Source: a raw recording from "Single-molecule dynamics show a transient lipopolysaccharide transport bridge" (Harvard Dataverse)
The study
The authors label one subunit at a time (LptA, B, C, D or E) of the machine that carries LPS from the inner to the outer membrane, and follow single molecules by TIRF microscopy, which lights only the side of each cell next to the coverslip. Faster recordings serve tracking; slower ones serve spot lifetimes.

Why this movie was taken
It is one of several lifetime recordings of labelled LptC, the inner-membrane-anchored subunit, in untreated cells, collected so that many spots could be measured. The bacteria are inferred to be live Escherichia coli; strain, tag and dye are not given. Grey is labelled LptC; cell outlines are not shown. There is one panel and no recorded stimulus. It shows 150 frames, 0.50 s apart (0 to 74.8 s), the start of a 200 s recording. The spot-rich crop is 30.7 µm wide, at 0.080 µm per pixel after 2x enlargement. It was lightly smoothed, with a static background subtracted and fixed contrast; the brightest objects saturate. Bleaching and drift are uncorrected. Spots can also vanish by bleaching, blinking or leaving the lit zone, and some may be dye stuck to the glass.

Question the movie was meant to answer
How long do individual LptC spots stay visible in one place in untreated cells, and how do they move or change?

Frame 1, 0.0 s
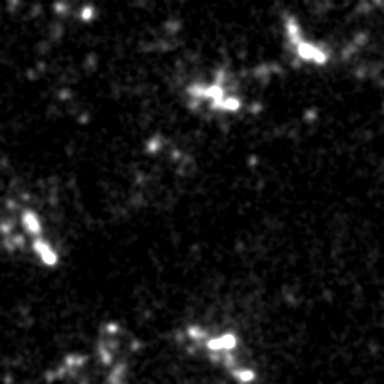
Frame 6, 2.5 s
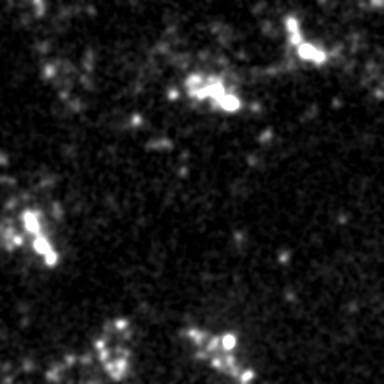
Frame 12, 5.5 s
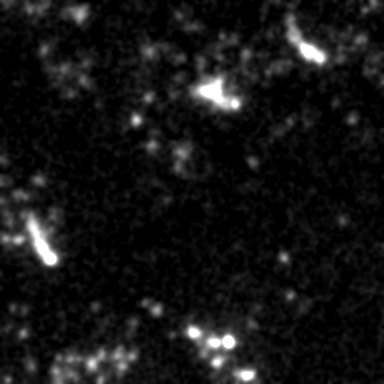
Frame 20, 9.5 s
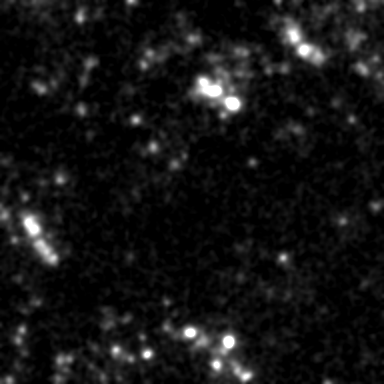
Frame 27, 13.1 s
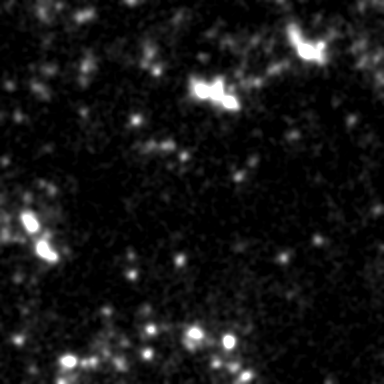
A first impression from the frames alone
One small patch repeatedly hosts compact LptC spots at about the same two sites. Frames: a compact spot sits at nearly the same place, within roughly 0.2 to 0.3 µm by eye, at 0.0, 5.5 to 6.0, 9.5, 16.6 to 17.1, 23.1, 27.6, 38.2 to 40.2 and 65.8 to 68.3 s. Shifting haze or other arrangements appear between. A second site about 1.3 µm away is occupied at 21.1 to 25.6, 27.6 and 40.2 to 41.7 s. The notes treated these as separate captures. Known: LptC in a bridge should be anchored by the outer membrane, where proteins move little. Inference: LptA-LptD/E docking sites may outlast each LptC visit, so successive LptC molecules stop at one place. The patch is not saturated, so this tests persistent sites better than the bright groups do. Small cell size, a preferred TIRF contact point or one blinking molecule could also give repeats.

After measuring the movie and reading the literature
LptC spots recur in one zone, cause unclear
Bright spots of a bacterial LPS-transport protein came back six times to a zone about 0.3 micrometres across in one patch, but whether this exceeds what an unevenly filled patch would give depends on how chance is modelled, so a lasting docking site is neither shown nor ruled out.

What would decide this cannot be run here: a second colour for the outer-membrane partner, an LptC mutant that cannot join the bridge, an inert membrane protein, and cell outlines. The cause is therefore untested.

LptC sits in the inner membrane and should stop when it joins a bridge to the poorly mobile outer membrane. If docking sites outlast each visit, later LptC molecules should stop at the same points. The first reader thought one patch showed this.

Recurrence is seen. Six stationary episodes fall near one end of the patch between frames 1 and 147, and 6 of the reader's 8 times give a clean fit. But this is a zone: separations reach 0.30 um, and implanted fixed spots in quiet windows scattered two to five times less. The box exceeds dark level in 140 of 150 frames, haze included. Site 2 is two positions 0.40 um apart.

Is it more than chance? Twelve close pairs compare with 3.2 for uniform placement (p=0.0005), 4.35 for median intensity (p=0.004) and 9.0 for brief detections (p=0.21). Smoothing the last map over 0.24 um gives p=0.0075, and its power is only 45% for a site used by 5 of 20 episodes. The patch alone cannot decide, and it was chosen by eye.

All four LptC movies show an excess of spots 0.08-0.20 um from earlier ones after at least 10 s (128 against 88 pairs); two LptB movies do not (11 against 13.3). The pooled LptC excess survives five detector settings but falls to 1.26x, p=0.04, when a dark gap is required. Against docking: no LptC excess below 0.08 um, a dip at 0.48-0.64 um, and strong reappearance in sparse, apparently off-cell areas of all six movies. LptB has few events and belongs to the same complex, so it is no inert control.

Could processing produce it? In part. Smoothing, 2x enlargement, TIRF projection and crowding can merge molecules and shape pair distances; fixed contrast and saturation hide steps; a spot-rich crop and a 74.8 s excerpt favour dense patches. Drift is unlikely.

The nearest paper opened shows an outer-membrane-bound colicin clustering inner-membrane TolA (PMC5852019); another finds LptD all around the cell (PMC11898776). I found no report of LptC site reuse, but the source could not be opened. Verdict: recurrence in one patch partly confirmed; persistent docking neither shown nor excluded, about 15%.

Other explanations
1. One or a few lasting emitters blinking, dimming or missed by the detector (about 20%). For: in sparse areas most reappearances are within 1 px (main 47 of 63, other2 15 of 26, other4 45 of 53); site 1 exceeds dark level in 140 of 150 frames; the LptC excess falls from 1.44x to 1.26x when a dark gap is required. Against: only 2 of 15 site-1 pairs are within 1 px, though crowding may shift fits.

2. Lasting outer-membrane docking sites or clusters reused by successive LptC (about 15%). For: LptC excess at 0.08-0.20 um in 4 of 4 movies, robust to settings, ratio near 1 at 0.20-0.32 um; several density nulls beaten in the patch. Against: no LptC excess under 0.08 um; weaker with a dark gap; a dip at 0.48-0.64 um (0.77x) suggests crowding shapes the pair statistics; no molecular identification.

3. Confinement in an inner-membrane zone unrelated to bridges (about 10%): fits the 0.1-0.3 um scale; untested.

4. Drift or repeated frames: not supported.

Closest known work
Nearest opened: PMC5852019 (passages read). Colicin E9 couples inner-membrane TolA to outer-membrane islands; TolA slows, clusters and co-localises with them. Same principle of the outer membrane positioning an inner-membrane partner; different proteins. Left as new, if real: successive LptC stops recurring within 0.2 um without a colicin.

PMC11898776 (passages read): LptD-Halo lies all around E. coli, including old poles with no new LPS; docking points 'do not appear to be limited' and bridge formation is the likely control step. Same machine; no single-LptC revisits in the passages read.

PMC5147803 (abstract and passages read): TonB and FepA confined to radii of 0.266 and 0.180 um. Similar length scale; confinement, not reuse.

PMC10842706 (source, not opened): by title, transient bridges from single-molecule dynamics.

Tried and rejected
My first conclusion, that uneven brightness mostly explains the patch, was weakened: it rested on one conservative null, and the power and smoothing tests plus the intensity null do not support it firmly. Novelty was changed from 'artefact' to 'not found in print', since no artefact was proved; the search was limited and the source unread.
Uniform placement as the only null: rejected, patch unevenly filled. Drift and repeated frames: not supported. One fixed blinking dye at site 1: unlikely but not excluded. Site 2 as one site: split in two. Counting molecules by intensity steps: not attempted (smoothing, saturation). Old-pole reading: no outlines. The patch was picked by eye; its rank among all patches was not tested. The remaining 125 s of the recording and unprocessed pixels were not available.

